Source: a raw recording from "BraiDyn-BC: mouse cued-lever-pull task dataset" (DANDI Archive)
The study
25 water-restricted, head-fixed mice learned over 15 sessions to pull a lever with the right forelimb within 1 s of a tone and hold it for a water drop. Cortex-wide calcium imaging was paired with behavioural measurements; mice were also imaged at rest and, after training, anaesthetised during sensory stimulation.

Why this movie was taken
One of many sessions, collected to relate cortical activity to movement and learning; not chosen for its content. Awake female VGluT1-Cre::Ai162 mouse VG1-GC#125, training day 7. GCaMP6s in excitatory neurons, imaged through intact skull, reports population calcium, not single cells. Olfactory bulbs top, visual cortex bottom, left hemisphere left. Left panel: blue-excited fluorescence, fixed contrast. Right: blue minus violet dF/F (brighter = more active), -5.5 to +27.0% against each pixel's 25th percentile; some vessel signal remains. Nine raw frames averaged per frame, about 0.3 s apart, 0-59.4 s; scale not recorded. Tone with successful pull 3.9 s; water 4.1 s. Main lever bouts: 4.1-8.6, 10.5-11.7, 31.7-33.3, 36.6-39.5, 42.5-44.6, 46.9-49.6, 52.4-55.8, 57.7-59.3 s; shorter pulls between 13.7 and 28.9 s. Licks 4.7-8.2 s and briefly around most later bouts.

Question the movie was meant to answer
Does activity across dorsal cortex change around the tone, pulls, licks and water, and if so where and when?

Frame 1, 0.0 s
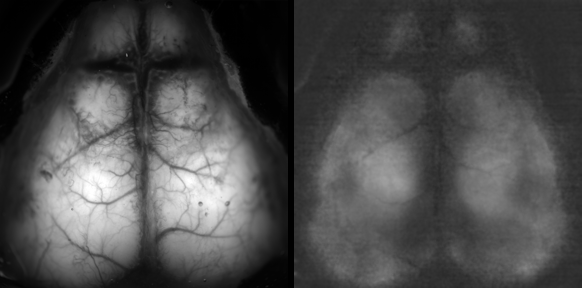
The dorsal cortex of this awake mouse is already unevenly active almost four seconds before the tone. Its excitatory neurons carry GCaMP6s, which brightens as calcium enters spiking cells and their processes. Each pixel therefore pools many neurons and their neuropil, and because the sensor decays slowly, the signal trails the spiking.

The cortex normally works as connected areas: frontal motor regions help plan and drive limb and tongue movements, the parietal somatosensory areas behind them receive touch and body-position signals, retrosplenial cortex lies along the posterior midline, and visual cortex sits at the back. Right forelimb control and sensation are mainly crossed, so the left hemisphere is the one to watch when tone, pull and water arrive, although licking and arousal can engage both sides.

At this moment calcium is moderately raised in the limb and trunk somatosensory territory of both hemispheres, strongest on the left (about 13% against 9% on the right), while medial frontal and retrosplenial cortex stay near their low reference level. A lever pull is recorded at the very start of the clip, so this probably reflects touch and position signals from the right forelimb as that pull ends, together with posture or other limb movements. A single frame cannot separate these. The olfactory bulbs are only faintly above reference.

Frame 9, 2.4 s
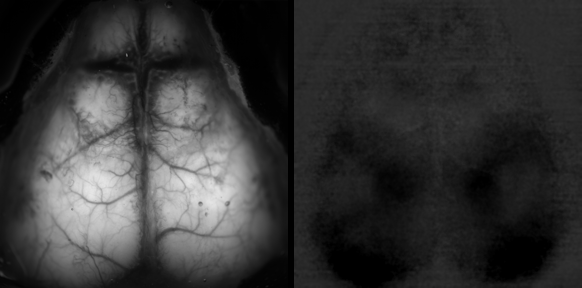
The excitatory network across both hemispheres quiets in the last seconds before the tone, while the olfactory bulbs go through a separate burst of activity. Calcium in limb and trunk somatosensory cortex drains away within about 1.5 s, the left focus lasting longest, as expected if firing dropped and GCaMP6s then slowly released its calcium. By 2.1-2.4 s these territories and the posterolateral visual areas sit below their reference level on both sides. The symmetry suggests a shared change in brain state, perhaps the end of the earlier movement, rather than preparation of the right forelimb. The uncorrected fluorescence dips almost as far, and the blood-sensitive part of the signal is near its baseline, so blood volume explains little of it.

Both bulbs rise together by 0.3 s, stay high through 1.5 s and fade by 2.4 s. Mitral and tufted cells, the bulb's output neurons, are probably responding to a sniffing bout or odour; sniff timing strongly shapes their population calcium in awake mice (PMC3610170). The bulbs rise while cortex falls, so they are not simply following a cortex-wide change.

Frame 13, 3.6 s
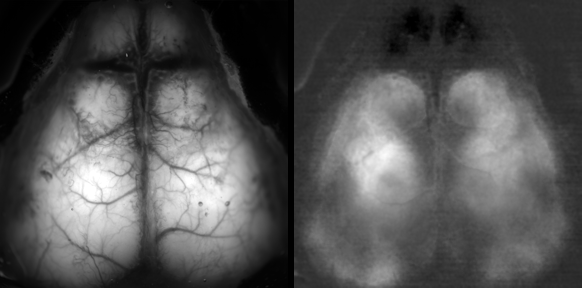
Excitatory neurons across the dorsal cortex become active about a second before the tone, so the tone cannot have started this wave. The mouse touches the lick sensor at 2.9 s, without a pull, and the wave grows around that contact: calcium first rises faintly in lateral frontal motor cortex on both sides at 2.7 s, then jumps at 3.0 s. By 3.3 s it has strengthened and spread into lateral somatosensory cortex, probably including face and mouth areas, while medial parietal cortex lags. A tongue or jaw movement is therefore the likeliest source of this bilateral phase, with arousal or reward expectation added. Posterior visual areas recover from their dip by 3.3 s.

At 3.6 s the pattern turns lopsided: left limb somatosensory cortex rises abruptly and becomes the strongest focus, about 22% against 16% for its right forelimb counterpart. Because right-limb control and sensation are crossed, the mouse is probably already moving or bracing the right forelimb before the tone, with returning touch and position signals adding to motor drive.

The bulbs fall below reference as cortex rises, again behaving separately. Transiently bright midline vessels warn of some blood or brain-motion contribution, but the broad regional rise is not vessel-shaped.

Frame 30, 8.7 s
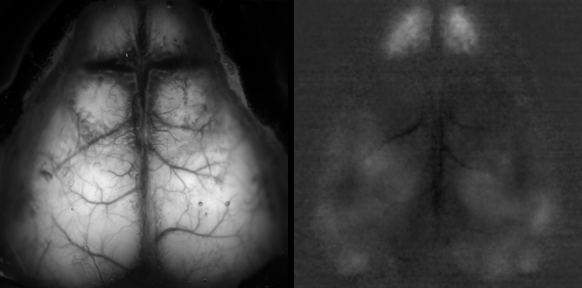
Left limb somatosensory cortex carries the main response around pull and water, consistent with crossed touch and position feedback from the right forelimb. Its forelimb territory peaks in the frame that begins at the tone, 3.9 s (about 26% against 19% on the right), on a rise that started before the tone, so the sound did not launch it. By 4.5 s the activity has moved toward the midline and back, probably into hindlimb-trunk territory, while frontal cortex has dimmed. Posterior visual areas brighten on both sides, perhaps through arousal or movement.

As licking begins at 4.7 s, frontal motor cortex rises again bilaterally, peaks at 5.1 s and is already falling by 5.4 s. Paired far-lateral foci appear with it, peaking at 5.1 s and still distinct at 6.0 s; tongue and face activity is a likely source, because they lie in front of the area that answers white noise in a later anaesthetised recording of this mouse. As the left focus fades, hindlimb-trunk territory becomes slightly stronger on the right by 6.6-7.8 s, possibly from bracing with other limbs, while forelimb territory stays at least as strong on the left.

Cortex is close to reference at 8.7 s, having declined while lever bout and licking continued. Its activity therefore does not simply track holding or licking. Darkened vessels suggest a delayed blood-flow increase. The bulbs switch on by 4.5 s and stay active, probably with sniffing.

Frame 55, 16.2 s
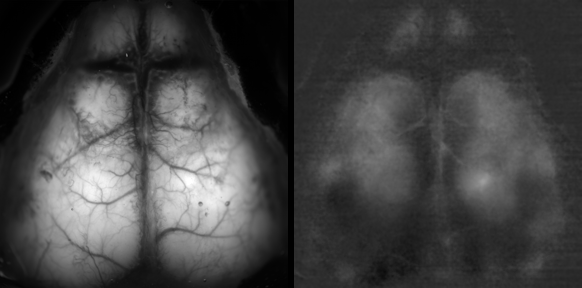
The cortex moves from a shared quiet state into a series of distinct network patterns, with no further tone listed. Just after lever release, in one of the stillest periods recorded, excitatory activity drops on both sides by 9.9 s and is lowest in limb and lateral somatosensory cortex at 10.2 s. The blood-sensitive signal is near baseline then, so this looks mainly like reduced firing.

Before the lever moves again at 10.5 s, calcium already climbs along the medial frontal strip and in right posterolateral cortex, at 10.2 s. By 10.8-11.4 s visual and posterolateral cortex surge on both sides, including possible association areas. Left limb cortex does not dominate as it did in the rewarded pull, so arousal or whole-body movement is a likelier driver than the right forelimb alone. Lateral frontal cortex joins only weakly, as licks begin at 11.3 s. Visual activity lingers at 12.6 s, then lateral frontal cortex takes over at 13.8 s, together with the licks and short pull at 13.7 s, when vessels are bright.

At 14.4 s the left forelimb territory clearly leads (about 16% against 9%), as crossed feedback from that pull predicts, and by 14.7-15.0 s both hindlimb-trunk areas are high and nearly matched, probably through stepping or bracing. After a brief dip at 15.6 s, frontal cortex is active again by 16.2 s, the right limb-trunk focus recovering ahead of the left, with visual cortex low. The bulbs are strong at 11.1 and 15.0 s but weak when frontal cortex leads.

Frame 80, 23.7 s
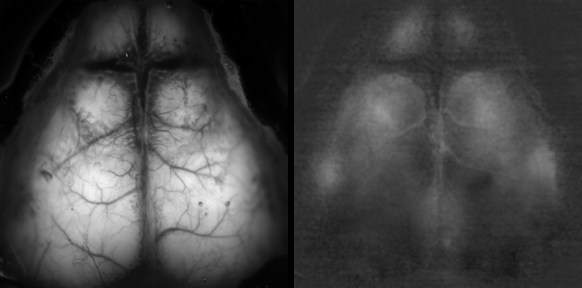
Cortical activity keeps running through one bilateral sequence, with no further tone listed: a frontal motor and lateral somatosensory state, overlapped and followed within about half a second by a limb-trunk somatosensory state, with the bulbs brightening as frontal activity fades. Around the short pull and licks at 16.1-16.4 s all three regions rise together. By 17.4 s frontal calcium has fallen while both limb-trunk areas and bulbs are active. Cortex is then broadly quiet at 18.6 s, with visual areas far below reference. Frontal and lateral cortex surge again from 19.2 s, with a lick contact at 19.3 s and a pull from 19.4 s, and peak at 20.1 s as the bulbs go dim; by 21.0 s limb-trunk cortex, visual cortex and bulbs have taken over.

The left limb-trunk focus is strongest at 21.0 s, just as another short pull starts, so it fits right-forelimb feedback from the earlier 19.4-20.1 s pull better; the strong right focus suggests whole-body movement too. The 21.1 s pull comes without a lick, and frontal cortex simply goes on falling. Calcium collapses by 22.5 s, while the bulbs stay active.

At 23.7 s, with licks from 23.5 s, frontal cortex returns moderately, joined by paired far-lateral foci and weak retrosplenial activity. These foci lie in front of this mouse's noise-responsive cortex, so mouth or face somatosensory cortex is likelier than auditory cortex. The recurrence suggests orofacial movement drives the frontal-lateral state and body movement the limb-trunk state. Bright vessels during frontal phases mean a small part of that rise may be blood-related.

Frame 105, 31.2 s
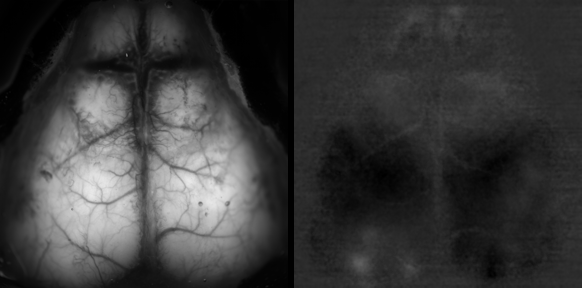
The frontal-lateral and limb-trunk networks largely overlap when the drive is strong, and a pull without a lick does not recruit the frontal one. At 24.9 s the frontal state has given way to the limb-trunk state, with both somatosensory foci active, the right forelimb territory stronger, and the bulbs bright. Cortex then falls broadly to or below reference by 26.1 s. From 26.7 s, with a lick contact and a short pull, frontal and lateral areas rise, and by 27.6 s limb-trunk areas are high with them on both sides while the bulbs are dim, probably through vigorous movement with arousal. Frontal activity ends first; limb-trunk and visual cortex remain active at 28.8 s, after the bulbs have risen strongly from 28.2 s, perhaps with renewed sniffing.

The brief pull at 28.9 s comes without a lick: frontal and lateral cortex stay within a few percent of reference, and limb cortex only pauses in its decline. So a small forelimb movement alone need not engage the frontal network.

At 30.0 s midline vessels brighten while frontal cortex is low, so this vascular or motion signal is not tied to frontal activity. By 31.2 s, half a second before the next lever bout, limb somatosensory cortex is deeply quiet on both sides, with only faint frontal activity and small left visual foci. No left-limb preparation is visible yet.

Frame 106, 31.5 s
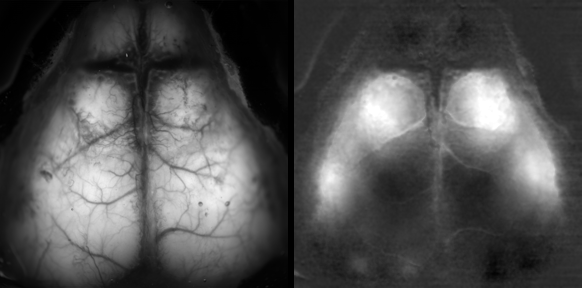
The frontal motor and lateral somatosensory network switches on in both hemispheres within about 0.3 s, around the start of the 31.7 s lever bout and with no tone listed. The faint frontal activity at 31.2 s was probably its leading edge. Excitatory neurons in lateral frontal cortex now hold very high calcium, slightly more on the right, along with a strip running back to paired lateral foci, probably face and mouth or secondary somatosensory cortex.

Limb-trunk somatosensory cortex recovers only partly and stays low, including on the left, so crossed right-forelimb feedback is not yet evident. The bilateral pattern fits a self-initiated action that includes licking or other face movement, perhaps with reward expectation, better than a forelimb command alone. Because each frame averages 0.3 s, drive before the pull cannot be cleanly separated from its onset.

The bulbs dim again, as in earlier frontal surges. Bright vessel edges suggest some motion or blood signal, but blood volume usually changes too slowly to explain so large a regional jump.

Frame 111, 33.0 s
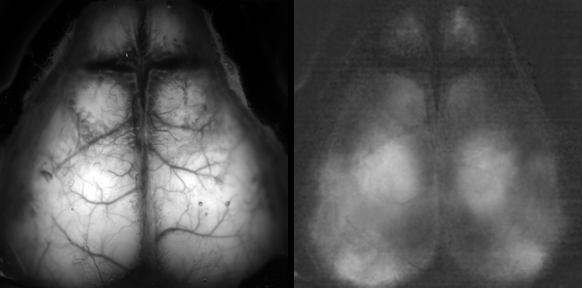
The cortex passes from frontal drive to crossed limb feedback during this self-initiated pull. Frontal motor and lateral somatosensory neurons stay highly active at 31.8 s. Frontal calcium then drops by about a third at 32.1 s but remains high through 32.4 s, while licks continue to 32.3 s, and falls away by 33.0 s. The drive therefore fades as licking ends, with the lever still held. Activity meanwhile appears in limb somatosensory cortex; its left forelimb territory leads from 32.1 s and is clearly dominant at 32.4-32.7 s (about 25% against 17%). The crossed signal missing at 31.5 s has now arrived, 0.4-0.7 s into the bout, and probably combines touch and position feedback from the right forelimb with motor drive.

The left focus begins in front of and lateral to a quieter patch, which fills in by 33.0 s. Forelimb territory probably leads and hindlimb-trunk territory follows. By then the right side has closed much of the gap (about 13% against 16% in hindlimb-trunk territory), suggesting bracing or postural adjustment before release. Posterolateral visual areas also rise, and the bulbs switch on only at 33.0 s, once frontal activity is low. The midline vessel flash at 32.4 s may be brain motion or residual blood signal.

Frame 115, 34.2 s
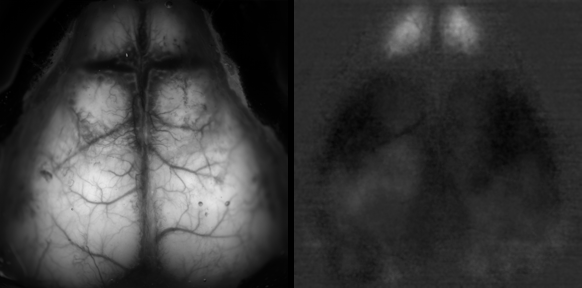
Excitatory activity across the dorsal cortex shuts down around lever release at 33.3 s, from front to back. Lateral frontal cortex reaches reference by 33.6 s and lateral somatosensory cortex, equally active at bout onset, by 33.9 s; both sit below it on each side at 34.2 s. Limb-trunk and posterolateral visual areas hold their calcium longer, then lose most of it between 33.6 and 34.2 s. That is quick enough to suggest that firing stopped near release and GCaMP6s then unloaded its calcium.

The left hindlimb-trunk focus outlasts the right (about 8% against 4% at 33.9 s). Touch and position signals from the right forelimb letting go may sustain it, while bracing input to the right hemisphere fades sooner. The frontal dip could be true suppression, but a dark vessel and the roughly 2 s delay after the frontal surge also fit a blood-volume increase.

The bulbs strengthen by 33.3 s and stay high as cortex falls, probably with sniffing, so no global signal loss explains the shutdown.

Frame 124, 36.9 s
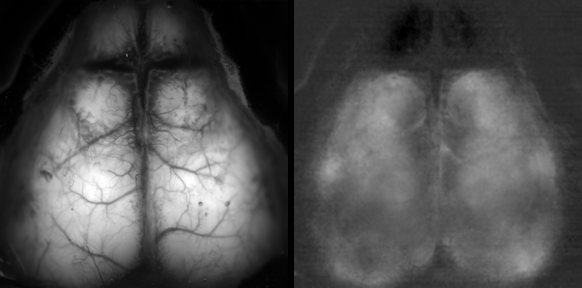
Excitatory networks move from rest into a new self-initiated pull, and medial frontal and retrosplenial cortex lead. Limb-trunk and visual cortex first sink to their deepest low, by 35.4 s, after lateral frontal cortex has recovered from its own dip. The load sensor shows the mouse at its stillest of the whole clip from 34 to 36 s, and the blood-sensitive signal over limb cortex is at baseline, so the limb low probably means little sensory and motor drive rather than extra blood.

By 36.0 s, about 0.6 s before the 36.6 s bout, calcium rises in both medial frontal and retrosplenial areas while limb-trunk cortex stays low. That may be preparation or arousal, since small unlisted movements cannot be excluded. Licking starts at 36.5 s, and in the 36.6 s frame almost the whole dorsal cortex activates, frontal areas most. By 36.9 s limb-trunk, lateral and posterolateral visual areas have joined while lateral frontal cortex is still climbing. The limb signal is nearly symmetric, so body-wide movement and arousal probably outweigh crossed forelimb feedback so far.

The bulbs fall below reference by 35.4 s, before the surge, so frontal activation cannot be what switches them off here.

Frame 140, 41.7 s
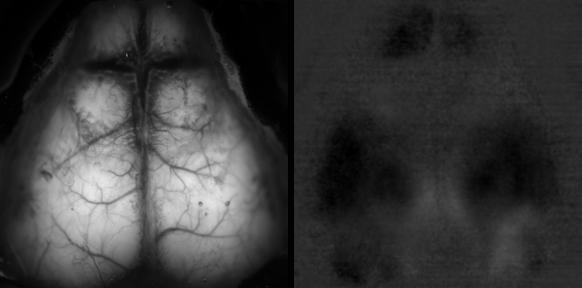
The cortex repeats the sequence of the 31.7 s pull: frontal drive, limb-trunk feedback, then shutdown from front to back. This time the right limb-trunk cortex leads, at 37.2-37.5 s (about 17-20% against 11-15%), and by 37.8 s both sides hold very high calcium and are matched, so this longer pull probably begins with bracing or stepping by other limbs as well as right-forelimb feedback. The left focus again surrounds a quieter patch that fills in by 38.4 s, supporting forelimb territory leading hindlimb-trunk.

Lateral frontal cortex is back at reference by 39.3 s, well after licking stopped at 36.9 s and while the lever is still held, so holding does not require sustained frontal activity. The left limb focus then outlasts the right, through release at 39.6 s, as crossed feedback predicts. The bulbs switch on at 38.1-38.4 s as frontal activity fades, and off by 40.8 s.

Lateral frontal cortex rises briefly at 40.8-41.1 s. By 41.7 s, in another still period, limb and lateral somatosensory areas are deeply low, while retrosplenial cortex is faintly raised 0.8 s before the next bout, possibly preparation but too weak to be sure.

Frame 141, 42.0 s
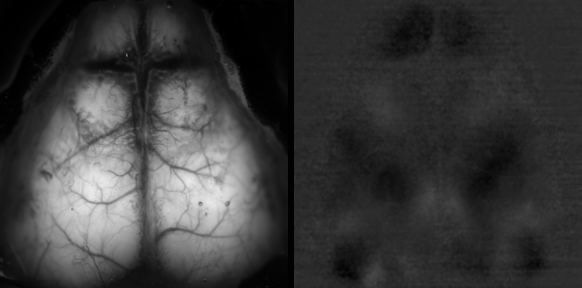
Lateral somatosensory cortex comes out of its low on both sides about half a second before the 42.5 s bout. Calcium climbs about 3% within 0.3 s in each hemisphere, so neither leads clearly. On the left it leaves mainly a small low patch in the probable hindlimb-trunk territory, while a low band persists across the right limb region. A faint frontal rise also appears on both sides, below 1%. A shared early drive or a small movement before the listed pull could explain this, but nothing yet points to the right forelimb. Returning to reference is also not strong activation, although its speed favours a neural change over recovery from a blood-volume dip.

Retrosplenial cortex stays faintly raised without growing, so it adds little support for preparation. Right visual cortex falls by about 2% and a lateral left visual patch stays low, so this is not a cortex-wide arousal surge. The bulbs were already low and remain so, again before any strong frontal activation.

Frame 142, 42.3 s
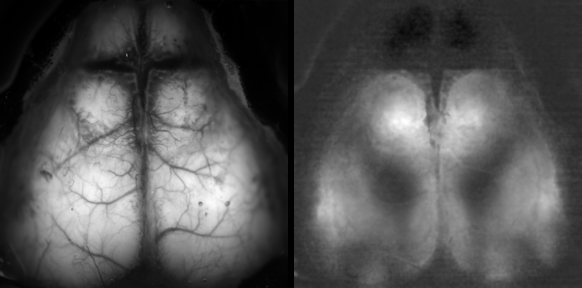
Frontal motor cortex now fires strongly on both sides, with the left ahead, as the mouse launches its next self-initiated pull. Within one frame calcium jumps from near reference to a bright focus in left frontal cortex, with a slightly weaker partner on the right. This fits a crossed command to the right forelimb better than the slightly right-weighted surge at 31.5 s, although a lick contact also falls at 42.5 s. The frame's averaging window reaches the 42.5 s onset, so planning and execution cannot be separated.

Retrosplenial cortex and paired far-lateral posterior areas rise together, and the low visual patches vanish. The lateral foci overlap the region that answers white noise in a later anaesthetised recording of this mouse, so auditory or neighbouring association cortex is likely, though no tone is listed. The broad arousal-like recruitment absent at 42.0 s has therefore arrived, probably with whole-body movement. Probable hindlimb-trunk territory stays low in both hemispheres, so strong limb feedback has not yet appeared, repeating the frontal-first order. This sudden regional rise is too fast for blood volume alone. The bulbs remain off.

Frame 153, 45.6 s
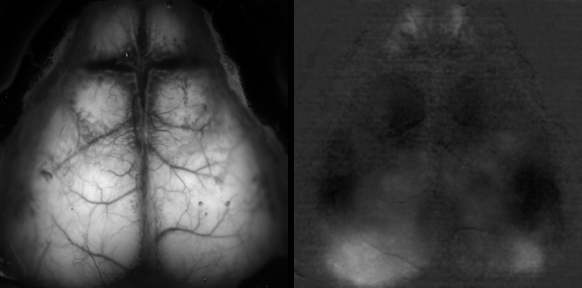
The cortex runs through the same pull sequence as before, but limb feedback does not simply follow the crossed rule. By 42.9 s, just into the bout, lateral frontal motor cortex is equally active on both sides, so the left lead was brief and is weaker evidence for a right-forelimb command. As frontal activity fades, limb-trunk somatosensory neurons take over, and the right focus is stronger at 43.2-43.5 s, probably through left-limb bracing or stepping.

The left hindlimb-trunk focus brightens again at 44.7 s, within 0.3 s of release at 44.6 s. Left posterior visual cortex jumps in the same frame, so release may bring feedback from the right forelimb, a wider postural change, or both; lingering calcium would not produce a fresh rise. Both limb foci collapse by 45.6 s, while lateral somatosensory and frontal cortex fall below reference.

Posterior visual cortex alone stays strongly active, more on the left, so it is controlled separately from limb feedback; arousal or visual input may sustain it. The bulbs switch on by 43.8 s and are fading at 45.6 s.

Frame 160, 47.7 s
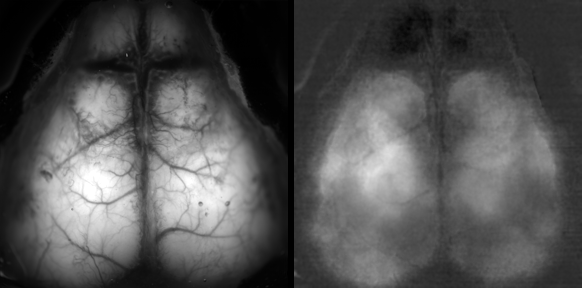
The left hemisphere now gives the clearest crossed motor-to-sensory sequence of these self-initiated pulls. Cortex first finishes emptying: visual calcium fades by 46.2 s and lateral somatosensory areas sit deeply low, especially on the left. Around the 46.9 s onset, with licks from 46.8 s, frontal motor neurons activate on both sides, joined by a right lateral focus, so the start is not left-led. The bright midline vessels at 46.8 s may reflect brain motion or residual blood signal.

Activity then spreads across most of the dorsal cortex, and by 47.1-47.4 s a left frontal focus, probably forelimb motor cortex, outgrows its right partner. Left limb somatosensory cortex surges at 47.7 s, about 0.8 s into the bout and well above the right. Its front and lateral rim is brightest, again suggesting that forelimb territory leads. Motor drive followed by touch and position feedback from the right forelimb fits this order, although direct motor-to-sensory input could contribute.

The bulbs switch off by 46.2 s, before the frontal surge, and are lowest at 47.4 s.

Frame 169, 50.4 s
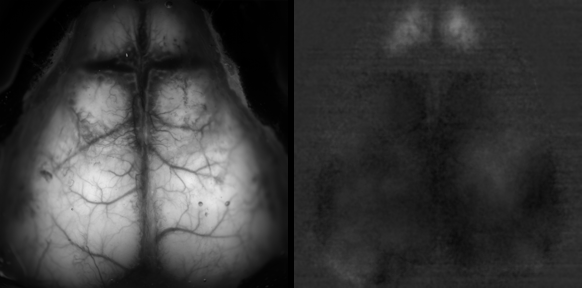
The self-initiated pull passes from motor drive to limb feedback, then visual activity, and ends in a cortex-wide shutdown. By 48.0 s left limb somatosensory cortex holds high calcium in a compact focus while frontal activity fades. By 48.6 s its peak has moved backward, again suggesting forelimb then hindlimb-trunk recruitment, and the right focus has nearly caught up, probably through bracing.

Lateral frontal cortex is already low by 49.2 s, with the lever still held, so holding again needs no sustained frontal activity. Posterolateral visual areas peak then, more on the left, as they did late in the previous pull.

The left limb focus declines steadily through release at 49.6 s without a second rise, and by 50.4 s only the right keeps a faint trace. Left-sided release feedback, which I proposed earlier, is therefore not a consistent feature. Limb and visual activity both collapse after 49.8 s, probably from a shared loss of drive, perhaps deepened by blood volume. The bulbs switch on from 48.0 s and outlast cortex, though weakening.

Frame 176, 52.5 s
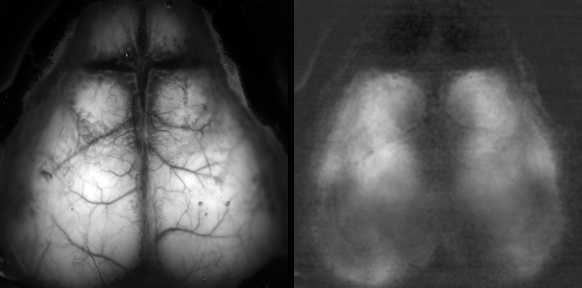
The cortex starts another self-initiated pull with the frontal-to-limb order seen before, but shifted earlier relative to the lever. Limb-trunk and visual areas sink to a deep low by 51.6 s, in a still period on the load sensor. At 51.9 s, half a second before the 52.4 s bout, frontal motor and lateral somatosensory neurons activate in both hemispheres while visual cortex is still low. Licking begins at 52.0 s, inside that frame, so this activity probably belongs to tongue and jaw movement rather than clean preparation of the pull.

Left forelimb somatosensory cortex starts to lead at 52.2 s, in the frame that reaches the lever onset, and by 52.5 s it clearly outshines the right (about 18% against 12%) while frontal activity persists. This focus appears earlier than the 0.4-0.8 s delay of previous left-led pulls, so forelimb feedback may begin before the listed pull, or motor drive contributes directly.

The bulbs decline from 49.8 s and pass below reference at 50.7 s. They lose roughly half their signal in 0.6 s, no faster than cortical areas empty in this recording, so the fall fits GCaMP6s unloading after bulb firing stops.

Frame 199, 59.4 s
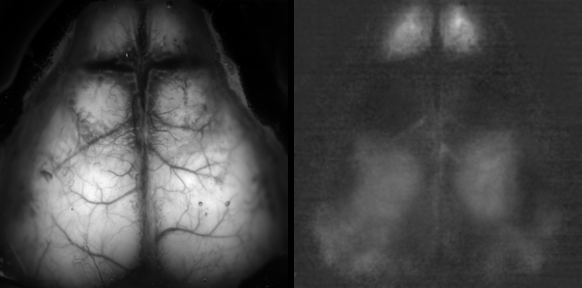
The cortex completes two more self-initiated pulls in the same order, frontal drive then limb feedback, but the left-sided bias is not constant. At 53.7 s limb-trunk somatosensory neurons hold very high calcium on both sides, left stronger, as frontal activity fades after the last lick at 53.1 s. Frontal cortex is slightly below reference by 54.9 s with the lever still held. The left focus then declines to nearly match the right by release at 55.8 s.

By 57.0 s limb and frontal cortex are quiet but posterior visual areas are active on both sides, so low visual activity is not a fixed prelude to pulling. Frontal and lateral somatosensory networks activate bilaterally from 57.6 s, the frame that contains the 57.7 s lever onset, and peak at 58.2 s during licking. Limb cortex follows with only a slight left lead at 57.9-58.2 s and is nearly matched by 58.5 s. Just after release, at 59.4 s, limb-trunk activity is modest on both sides, so bracing or whole-body movement probably contributes.

The bulbs again dim during frontal activity and recover late in each pull, trailing limb cortex and body movement by about 1 s, possibly linked to sniffing. With only one listed tone, the recurring pattern follows movement state more clearly than reward.

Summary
The dorsal cortex of this mouse works as a set of linked regions that switch on in sequence as behaviour changes. GCaMP6s reports the summed calcium of excitatory neurons. Two patterns recur: a frontal motor and lateral somatosensory state (23.7 s), and a limb-trunk somatosensory state (59.4 s). The second overlaps and follows the first by about 0.3-0.6 s.

Around the only listed tone, activity rose from 2.7 s with a lick contact at 2.9 s, left limb cortex peaked at 3.9 s, and frontal and lateral areas rose again as licking began (peak 5.1 s). Later self-initiated pulls (31.7, 36.6, 42.5, 46.9 and 52.4 s) ran from frontal drive to limb activity, probably combining motor output with touch and position feedback. Shutdown then spread across cortex, front to back after the 31.7 and 36.6 s pulls (34.2 s). The left limb focus often led, as crossed right-forelimb control predicts, but the right led at 37.2-37.5 s and 43.2-43.5 s, probably through bracing. Several of the deepest lows (10.2, 35.4, 41.7, 51.6 s) fall in or just after the stillest periods, and delayed blood volume explains little of them.

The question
Partly. Activity clearly changes around movement. Frontal and lateral cortex rise within about 0.6 s of nearly every lick onset, including a lick without a pull (2.9 s) and licks starting before the lever (52.0 s), but not after lick-free short pulls (21.1, 28.9 s). This network therefore follows tongue and face movement at least as well as the pull, although it fades during sustained licking (5.1-8.1 s). Limb somatosensory cortex rises from about onset to 0.8 s later (32.1-33.0, 47.7, 52.2 s), and follows overall body movement in 2 s averages (correlation about 0.7). Much of cortex falls around or after release (34.2, 50.4 s).

Tone and water effects remain unresolved: there is one trial, the wave began before the tone, and pull, water and licking overlap. Similar sequences without a listed tone favour movement state over reward. Aligning many trials and sessions, with licks and pulls modelled separately, would be needed.

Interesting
1. The olfactory bulbs often dim when frontal cortex is active and brighten about 1 s after limb activity and body movement (34.2, 59.4 s), sometimes dimming before the frontal surge (35.4, 46.2 s). The delay after limb activity also appears in a later session of this mouse. Breathing or sniffing may change with movement state. Confidence is high for the delay, low for its cause. Recording respiration would test this.

2. Frontal cortex returns to or slightly below reference while the lever is still held (39.3, 49.2, 54.9 s), after licking has stopped. Holding may need little frontal drive, and the frontal burst may belong largely to licking and movement onset. In other mice, premotor cortex of the mouth field holds more neurons responding to licking than to forelimb pulling (PMC10255067). Confidence is moderate. Pulls without licks, electrophysiology and brief frontal silencing during holds would separate these.

3. Posterior visual cortex can stay active when limb cortex is quiet, more on the left at 45.6 s. Eye movement, visual input or arousal could drive it. Confidence in the separation is high, in the cause low. Pupil and eye tracking, in light and darkness, would help.

